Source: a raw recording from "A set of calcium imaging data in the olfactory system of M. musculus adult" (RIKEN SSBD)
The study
In vivo two-photon GCaMP imaging of sensory neurons, their axon terminals in glomeruli, and mitral/tufted cells, comparing activity during nasal airflow (natural, artificial sniffing or continuous) and during odors at several dilutions.

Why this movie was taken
It is one trial of a series pairing valeraldehyde or benzaldehyde with periodic or continuous airflow. This one is valeraldehyde 1:100 with periodic airflow, one artificial sniff per 0.6 s (odor, dilution and airflow inferred from file labels, the sniff period also from the series' signals). The target is mitral/tufted cells of the olfactory bulb, probably their dendrites in glomeruli (inferred); the GCaMP variant is not recorded and no structure is labelled. Both panels show the same 509 x 24 µm strip, 0.66 µm per pixel. Top: fluorescence in gray. Bottom: dF/F against the mean of 47-52 s, blurred by 4 µm: black no change, red +30%, yellow +80%, white +150% or more, blue -25%, cyan -50%. 207 frames, 0.106 s apart, each the mean of 3 scans, cover 47.0-68.8 s of a 76 s recording. Odor onset is not recorded; about 54 s is inferred from sampled trials of the series. Motion and bleaching are not corrected, and detector offset is not subtracted.

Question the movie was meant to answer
Does fluorescence along the strip change with the sniff cycle or around the odor period, and if so where, when and in which direction?

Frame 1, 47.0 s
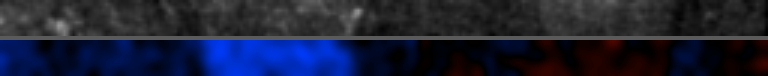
Mitral and tufted cells are the olfactory bulb's output neurons. Each typically sends one apical dendrite into a single glomerulus, where axons of sensory neurons expressing the same odorant receptor excite it with glutamate, while periglomerular and granule cell inhibition shapes its firing. GCaMP reports calcium entering during spikes and synaptic input, with a lag that smooths fast events. In other work, airflow alone can drive this pathway, partly because some sensory neurons respond to mechanical pressure (PMC13116878), so sniffing can pace the bulb without odor. This trial asks how valeraldehyde alters activity already paced by a sniff every 0.6 s.

The bulb is presumably still in odor-free air, and its activity is already uneven. One domain about 100 µm wide, the size of a glomerulus, sits about a fifth below its own 47-52 s mean, so its dendrites probably hold less calcium than usual, perhaps between sniff-driven peaks. Its neighbors are only slightly below their means, and a more distant patch is slightly above. The drop fills the domain and stops at its borders, which favors shared input to one glomerulus over tissue movement. Whether it follows the sniff needs later frames.

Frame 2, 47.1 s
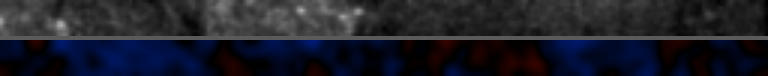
The mitral/tufted dendrites in the glomerulus-sized domain have probably just been excited together: within about 0.1 s their GCaMP signal climbs from about a fifth below its mean to near its mean, and the domain stands out brighter in the raw fluorescence. The rise spans nearly its whole width, as expected if many dendrites of one tuft share a burst of sensory glutamate, and calcium enters through synaptic receptors and voltage-gated channels. The speed suits calcium entry, since GCaMP usually falls more slowly than it rises.

The neighboring tissue barely changes, apart from a small rise at the neighbor's far edge. The more distant patch that was slightly above its mean is now slightly below, perhaps at another sniff phase, but that change is close to flicker. This local start and the steady bright spots outside the domain argue against whole-field movement, though a local focus shift remains possible. If the sniff drives this rise, it should recur near 47.7 s.

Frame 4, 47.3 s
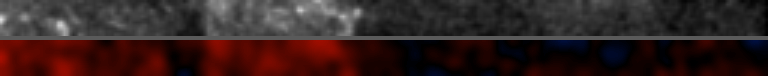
The glomerulus-sized domain passes the crest of its calcium transient: its GCaMP signal climbs to about a fifth above its mean by 47.2 s, then eases to just over 10% above by 47.3 s, as expected if sensory input was brief and calcium is now being cleared.

The neighboring tissue joins in sequence. The part farthest from the domain rises about 10% with it at 47.2 s, most of the intervening stretch turns positive only at 47.3 s, and the distant patch recovers from below its mean to near it. The dim stretch about 110 µm wide between the domain and the distant patch stays near its mean, so activity does not appear to spread continuously from one tuft to the next. That stretch is probably another glomerulus, weakly driven here, rather than empty tissue, because in a benzaldehyde trial of the same strip it follows the airflow as a unit. Separate glomeruli with different input latencies or local inhibition could explain the staggering, which also argues against whole-field movement. One cycle cannot yet establish sniff locking.

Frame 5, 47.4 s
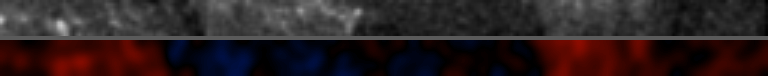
The mitral/tufted tufts are now clearly out of phase: a separate patch about 80 µm wide, probably another glomerulus, takes its turn as the first domain's transient ends. Its GCaMP signal goes from near its mean to roughly 10% above it within about 0.1 s, and it emerges from its dim surroundings in the raw fluorescence. The first domain meanwhile falls to slightly below its mean, while the late-rising neighbor stays elevated.

The order so far is first domain, neighbor, distant patch, spread over about 0.2 s. Different latencies of airflow-driven sensory input could produce this, and periglomerular inhibition may help cut the first domain short. Opposite changes rule out uniform brightening, but not a tilt or local focus shift. The first domain needed about 0.2 s to climb from trough to crest and has taken as long to fall only about halfway back, the faster rise and slower decay expected of calcium entry followed by clearance; recurrence each sniff would be stronger evidence.

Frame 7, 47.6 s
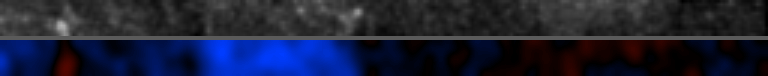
The tufts have returned almost to their starting state, closing one cycle about 0.6 s after the movie began. In the first domain, GCaMP signal keeps falling through 47.5 s to about a fifth below its mean, its opening level. The neighbor sinks from clearly positive to slightly below its mean, apart from one small spot, perhaps a single process or a slight focus shift. The distant patch holds its crest until 47.5 s, then drops to just above its mean, also as at the start.

Sensory drive has probably lapsed between sniffs, leaving pumps and exchangers to clear dendritic calcium, with local inhibition perhaps limiting further entry. The trough need not mean suppression below rest, because the reference mean includes the sniff-driven peaks. The restored pattern fits the sniff period and each glomerulus keeping its own phase, but periodic tissue movement could also repeat; another rise in the first domain should follow now.

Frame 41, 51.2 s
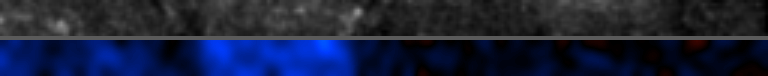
The mitral/tufted tufts hold a steady, airflow-paced rhythm before the inferred odor onset. After about six sniff periods the first domain is back in its trough, and its latest transient repeats the first one slightly smaller: GCaMP signal climbs from about a fifth below its mean at 50.6 s to roughly 16% above at 50.8 s, then sinks back by 51.2 s. The neighbor again lags by about 0.1 s, and the distant patch again rises as the first domain falls, though it crests only about 5% above its mean, a weaker cycle.

Recurrence near the 0.6 s period with each phase preserved makes sniff-paced sensory input the likeliest driver, with latency or inhibition differing between glomeruli. Trials of the same strip under continuous airflow lack this baseline rhythm, so it comes from the airflow pulses and not from heartbeat or breathing movement. The domain's bright spots stay in place while its whole tuft brightens, which disfavors sideways motion, though a focus shift driven by the pulses is harder to exclude. The neighbor's lone bright spot at 47.6 s does not return, so it was not a stable part of the cycle. Valeraldehyde's effect can now be judged against this baseline.

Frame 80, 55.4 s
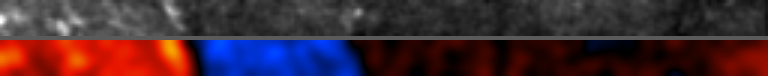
Valeraldehyde has probably reached the nose, and the tufts now respond in different directions. The neighbor, which rose only about 10% with each sniff before, is strongly recruited: its GCaMP signal jumps between 54.8 and 54.9 s, crests about 75-90% above its mean by 55.0-55.1 s and higher at its far edge, and remains about a third above at 55.4 s. Its sensory axons probably carry a receptor that binds the odor, with slow calcium clearance bridging sniffs. The tissue at the opposite end of the strip also rises, to roughly 35%.

The first domain loses its crest instead. Its peaks had already slipped from about 16% to 8-13% above its mean by 54.4 s, before the odor response; at 54.8 s it only reaches its mean, then falls to its usual trough of about a fifth below. Weaker glutamate release from its sensory axons could abolish its airflow response, as could inhibition through periglomerular or short-axon cells; in other work, suppressed mitral/tufted calcium nearly always came with suppressed glutamate input (PMC8059884). The distant patch gives a brief transient of about 25%, but now crests before the neighbor instead of after it, so its phase is not fixed. Stationary bright spots make sideways movement an unlikely cause.

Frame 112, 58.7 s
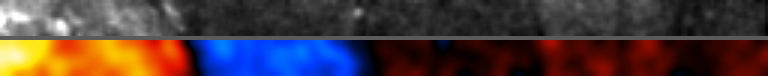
About four seconds after valeraldehyde probably arrived, the tufts have settled into opposite states. The first domain no longer visibly follows the sniff: its GCaMP signal stays about 25% below its mean through a whole cycle, some five points under its old trough. Its dendrites have probably lost their airflow-driven input, through odor suppressing its sensory axons or through odor-recruited inhibition; the frames cannot separate these. Nasal delivery has not failed, because the other tufts still pulse. The distant patch swings from slightly below its mean at 58.3 s to about 15% above at 58.5-58.6 s, roughly 0.3 s earlier in the sniff than before odor and now just ahead of the neighbor. It is probably driven partly by valeraldehyde itself, since under continuous airflow, with no airflow rhythm, it also pulses during this odor. The flat signal weakens rhythmic focus shift as the cause of the first domain's earlier rhythm.

The neighbor remains strongly driven, falling to about 10-20% above its mean at 58.4 s and climbing within 0.2 s to about 50% in most of its width and 100% or more at its far edge. Its drive pulses with each sniff, and it adapts unevenly: most of it crests about a quarter lower than in the first two odor sniffs, while the far edge has hardly declined. That far edge rises first and highest, perhaps a separate dendrite group or glomerulus. At the opposite end of the strip, the early rise has faded to near baseline.

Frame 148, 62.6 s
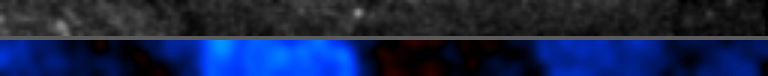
The odor-driven excitation has ended, most likely because valeraldehyde was removed: the neighbor stops pulsing at about 60.8 s, close to when it stops in the other periodic trials of this strip, with either odor. Its GCaMP signal then undershoots to about 16% below its mean at 61.5 s and by 62.6 s stays near or up to 10% below it through a whole cycle, so its dendrites have cleared the extra calcium.

The bulb has not simply returned to baseline. The first domain stays about 20-30% below its mean, and the distant patch, which still pulsed with each sniff during odor, now sits roughly 15% below with no clear crest. A faint rise in the first domain at 62.1-62.2 s, followed by a small one in the neighbor at 62.3 s, resembles the original order, so airflow probably continues but drives the tufts weakly. Lingering inhibition, or sensory axons left adapted or releasing less glutamate, could explain this. Bleaching is an unlikely cause: the dim stretch between the first domain and the distant patch stays near its mean, and in benzaldehyde trials of the same strip the first domain's rhythm returns soon after the odor.

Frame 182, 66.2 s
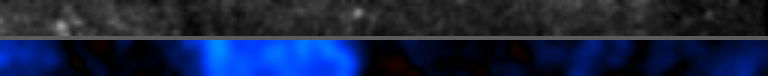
The airflow rhythm is returning to the tufts in its pre-odor order, though well below full strength. The first domain rises from about 27% below its mean to roughly 15% below at 65.8-65.9 s, then sinks back by 66.1 s. Most of the neighbor crests less than 10% above its mean at about 66.0 s, and the distant patch lifts from about 12% below to about 4% below at 66.0-66.1 s. Sniff-driven sensory input is therefore probably regaining its grip as inhibition or sensory adaptation fades.

The first domain's trough is nearly 10 points lower than before odor, but most of the loss is in its crest, once up to 20% above the mean, so each transient is less than half its former size. A uniform loss of fluorescence could lower both levels but would not shrink the transient this much, so a weaker response to each sniff is likelier. The neighbor's far edge, probably the part the odor drove hardest, stays below its mean throughout, perhaps because strong drive left it adapted or inhibited.

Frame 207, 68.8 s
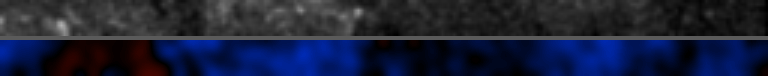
The tufts are again following the sniff in their pre-odor order, but the first domain's recovery remains partial. Over the last cycle its GCaMP signal is about 13% below its mean at 68.2 s, sinks to nearly 30% below at 68.6 s, then climbs within 0.2 s to about 10% below. Most of the neighbor crests only about 6% above its mean at 68.3-68.4 s, while the distant patch nearly reaches its mean at 68.4-68.5 s. The neighbor's far edge stays depressed.

The first domain's crest is little higher than at 65.9 s, so recovery is slow across several sniffs. The sniff evidently still reaches these dendrites, but each probably brings less calcium, through weaker sensory glutamate release or lingering inhibition. Bleaching is unlikely to explain it, because in two benzaldehyde trials of the same strip the domain's trough and crest are both back at baseline by now. In this trial, valeraldehyde probably drove the neighbor and suppressed the first domain's airflow response, with an aftereffect outlasting the odor-driven excitation. A second valeraldehyde trial shows the same sequence, which makes chance drift unlikely, although no blank trial is available.

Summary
Mitral/tufted dendrites collect sensory input glomerulus by glomerulus, and local inhibition shapes their response. From 47 to about 54 s, airflow paced them: each 0.6 s, the first domain's GCaMP signal swung about 20% either side of its mean, its crest slipping to about 10% by 54 s; the neighbor followed by about 0.1 s, and the distant patch rose as the first domain fell. From about 54.9 s, probably driven by valeraldehyde, the neighbor jumped to roughly 75-90% above its mean. It pulsed with each sniff until about 60.8 s; most of it crested highest in the first two odor sniffs and then about a quarter lower, while its far edge held near 100%. Meanwhile the first domain lost its crest and stayed about 25% below its mean, slightly under its old trough. The distant patch kept pulsing, but about 0.3 s earlier in the sniff. The neighbor then undershot to about 16% below its mean at 61.5 s. By 62.6 s the first domain and distant patch were depressed. A weak rhythm in the original order grew back from about 62.2 s, but at 68.8 s the first domain's crest was still about 10% below its mean and its trough nearly 10 points under the pre-odor level.

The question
Yes: fluorescence changes with the sniff and around the odor period, in different directions by place. Sniff-period cycling is clear in the first domain before odor (47-54 s) and in the neighbor during odor (54.9-60.8 s). The neighbor rises with odor, the opposite end of the strip rises briefly (55.1 s), and the first domain is suppressed (55-62 s) and recovers only partly (62.6-68.8 s). A second valeraldehyde trial repeats this, and trials of the same strip under continuous airflow lack the baseline rhythm, so the airflow pulses drive it. The movie answers where, when and in which direction clearly, but cause only partly. Odor onset is inferred, no sniff signal or blank trial is shown, and cell identity is unlabelled. Sideways motion is negligible and bleaching is unlikely, since the first domain recovers fully in benzaldehyde trials; focus shifts cannot be fully excluded. The percentages understate the true changes because detector offset was not subtracted.

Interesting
1. The domain most strongly paced by airflow is the one valeraldehyde silences, while its neighbor is recruited. Benzaldehyde drives that neighbor even harder, yet the first domain keeps its rhythm, so excitation of the neighbor alone is probably not enough to silence it; benzaldehyde also excites the first domain under continuous airflow, which could mask inhibition. Under continuous airflow, valeraldehyde does not clearly depress the first domain, so the loss is mostly of airflow-driven input. In other work, suppressed mitral/tufted calcium nearly always came with suppressed glutamate input (PMC8059884), which favors weaker sensory release. Imaging those axons, or silencing periglomerular or short-axon cells, would separate the causes.

2. Each tuft keeps its own sniff phase before odor, but during valeraldehyde the distant patch crests before the neighbor, about 0.3 s early. The advance repeats in a second valeraldehyde trial and is only about 0.05 s with benzaldehyde, so phase might carry odor information as well as reflect wiring. I am fairly confident of the shift; direct odor drive of the patch, which appears under continuous airflow, is the likeliest cause. Imaging aligned to recorded airflow would test it.

3. The neighbor dips as excitation ends, and its far edge, the most strongly driven part, stays depressed afterward. This could be a use-dependent aftereffect, such as afterhyperpolarization or reduced glutamate release. The dip recurs in most trials of the strip, but is smallest in a continuous-airflow benzaldehyde trial that drove the neighbor strongly, so my confidence in use dependence is low. Varying odor dilution and duration, with blank trials and paired sensory-axon imaging, would test it.

